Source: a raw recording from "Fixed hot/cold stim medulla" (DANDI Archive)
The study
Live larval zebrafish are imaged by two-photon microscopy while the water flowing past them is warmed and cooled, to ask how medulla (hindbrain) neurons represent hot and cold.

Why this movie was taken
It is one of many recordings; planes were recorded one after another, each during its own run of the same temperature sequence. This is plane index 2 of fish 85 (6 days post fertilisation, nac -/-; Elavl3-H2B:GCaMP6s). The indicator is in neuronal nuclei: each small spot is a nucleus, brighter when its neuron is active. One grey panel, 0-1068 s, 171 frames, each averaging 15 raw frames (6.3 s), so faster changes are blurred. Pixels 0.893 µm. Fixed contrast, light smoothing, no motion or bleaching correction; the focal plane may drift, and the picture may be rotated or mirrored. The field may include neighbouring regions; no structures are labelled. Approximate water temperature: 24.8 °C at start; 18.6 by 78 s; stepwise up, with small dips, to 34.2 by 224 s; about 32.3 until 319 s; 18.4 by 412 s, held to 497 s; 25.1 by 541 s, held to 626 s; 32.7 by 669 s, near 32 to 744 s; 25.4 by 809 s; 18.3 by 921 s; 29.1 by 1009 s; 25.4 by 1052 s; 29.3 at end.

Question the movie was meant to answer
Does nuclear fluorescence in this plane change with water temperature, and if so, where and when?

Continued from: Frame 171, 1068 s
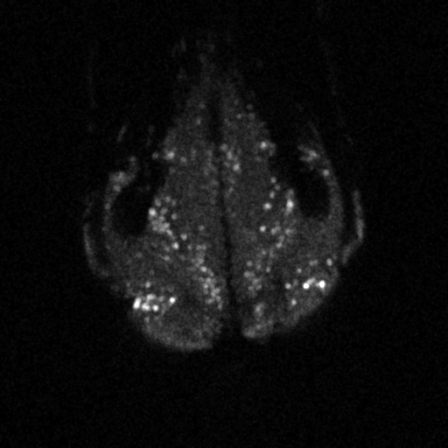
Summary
Thermal input from the skin probably reaches this mainly hindbrain plane and drives several bilateral neuronal populations. Their sustained firing loads nuclei with calcium and brightens GCaMP6s.

Two groups fire in the cold. The cluster beside the midline toward the taper fills first, from about 24 °C down, and holds roughly 15 to 20 bright nuclei near 18 °C but only 2 to 8 in the warm. The midline files near the broad end follow at about 20 to 22 °C: before 82 s, from about 396 to 509 s and from about 898 to 980 s. Both fall quiet as the water rewarms past roughly 21 to 24 °C.

Clusters beside the lateral hollows grow with warmth, firing from 151 to 302 s and 647 to 760 s, then thin unevenly on cooling. They enlarge again at 1068 s.

Lateral-edge groups near the broad end fire briefly, mostly as warming begins or resumes (82–107, 157–163, 207–232, 496–534, 635–666, 980–1011 and 1062–1068 s), and quieten during steady warmth, as adaptation would predict. A flare at 942 s, in steady cold, is an exception.

Oblique-band neurons are mixed. They join warm recruitment but also fire in short pulses (346–358, 685–760, 810–817 and 999 s) that better fit spontaneous activity, arousal or swim attempts, although behaviour was not recorded. The lateral cells active at 810 s are not the warming-edge groups. The tight paired files toward the taper seen near 119 and 547 s mostly follow focal shifts.

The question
Yes for several populations, with a focus caveat. The clearest case is cold: when frames with nearly the same tissue texture are compared, the taper cluster's signal falls about fourfold from 18 °C to above 26 °C, and the midline files are intense below 19 °C and almost silent at 21–23 °C. Three coolings give the same answer, and a neighbouring plane and another fish also brighten in all three cold periods. Warm drive beside the hollows is likely: clusters are large at 214 s and 647–760 s but short chains at 547 s. Edge responses to warming recur, but not exclusively.

The main limit is that tissue moves with temperature: 214 and 1068 s share one outline, 547 and 924 s show others. Some cells therefore enter or leave the plane. Registration in depth and single-cell traces are needed.

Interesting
1. The hollow-side core in one half is bright both hot and cold and weakest near 25 °C, even among frames with matching tissue texture. It may signal departure from a preferred temperature, or mix warm and cold cells. Confidence is moderate; it lags, staying fairly bright until about 817 s before dimming on the plateau near 25 °C. Volumetric imaging with slow, randomised steps would separate these.

2. Lateral-edge neurons lead hollow-side neurons by one or two frames at 635–647 and 1062–1068 s. They may carry an early rate-of-warming signal that downstream cells integrate, or the clusters may simply have a higher threshold, near 28 to 30 °C. The order is moderately secure; a causal link is a guess. Faster imaging across several warming rates, then ablating edge cells, would test it.

3. The taper cluster switches on a few degrees warmer than the midline files in the first and third coolings. Staggered thresholds could let the hindbrain encode how cold it is by how many groups are active. Confidence is moderate, because the listed water temperature may lag or lead the skin. Slow symmetric ramps with a probe beside the fish would tell.

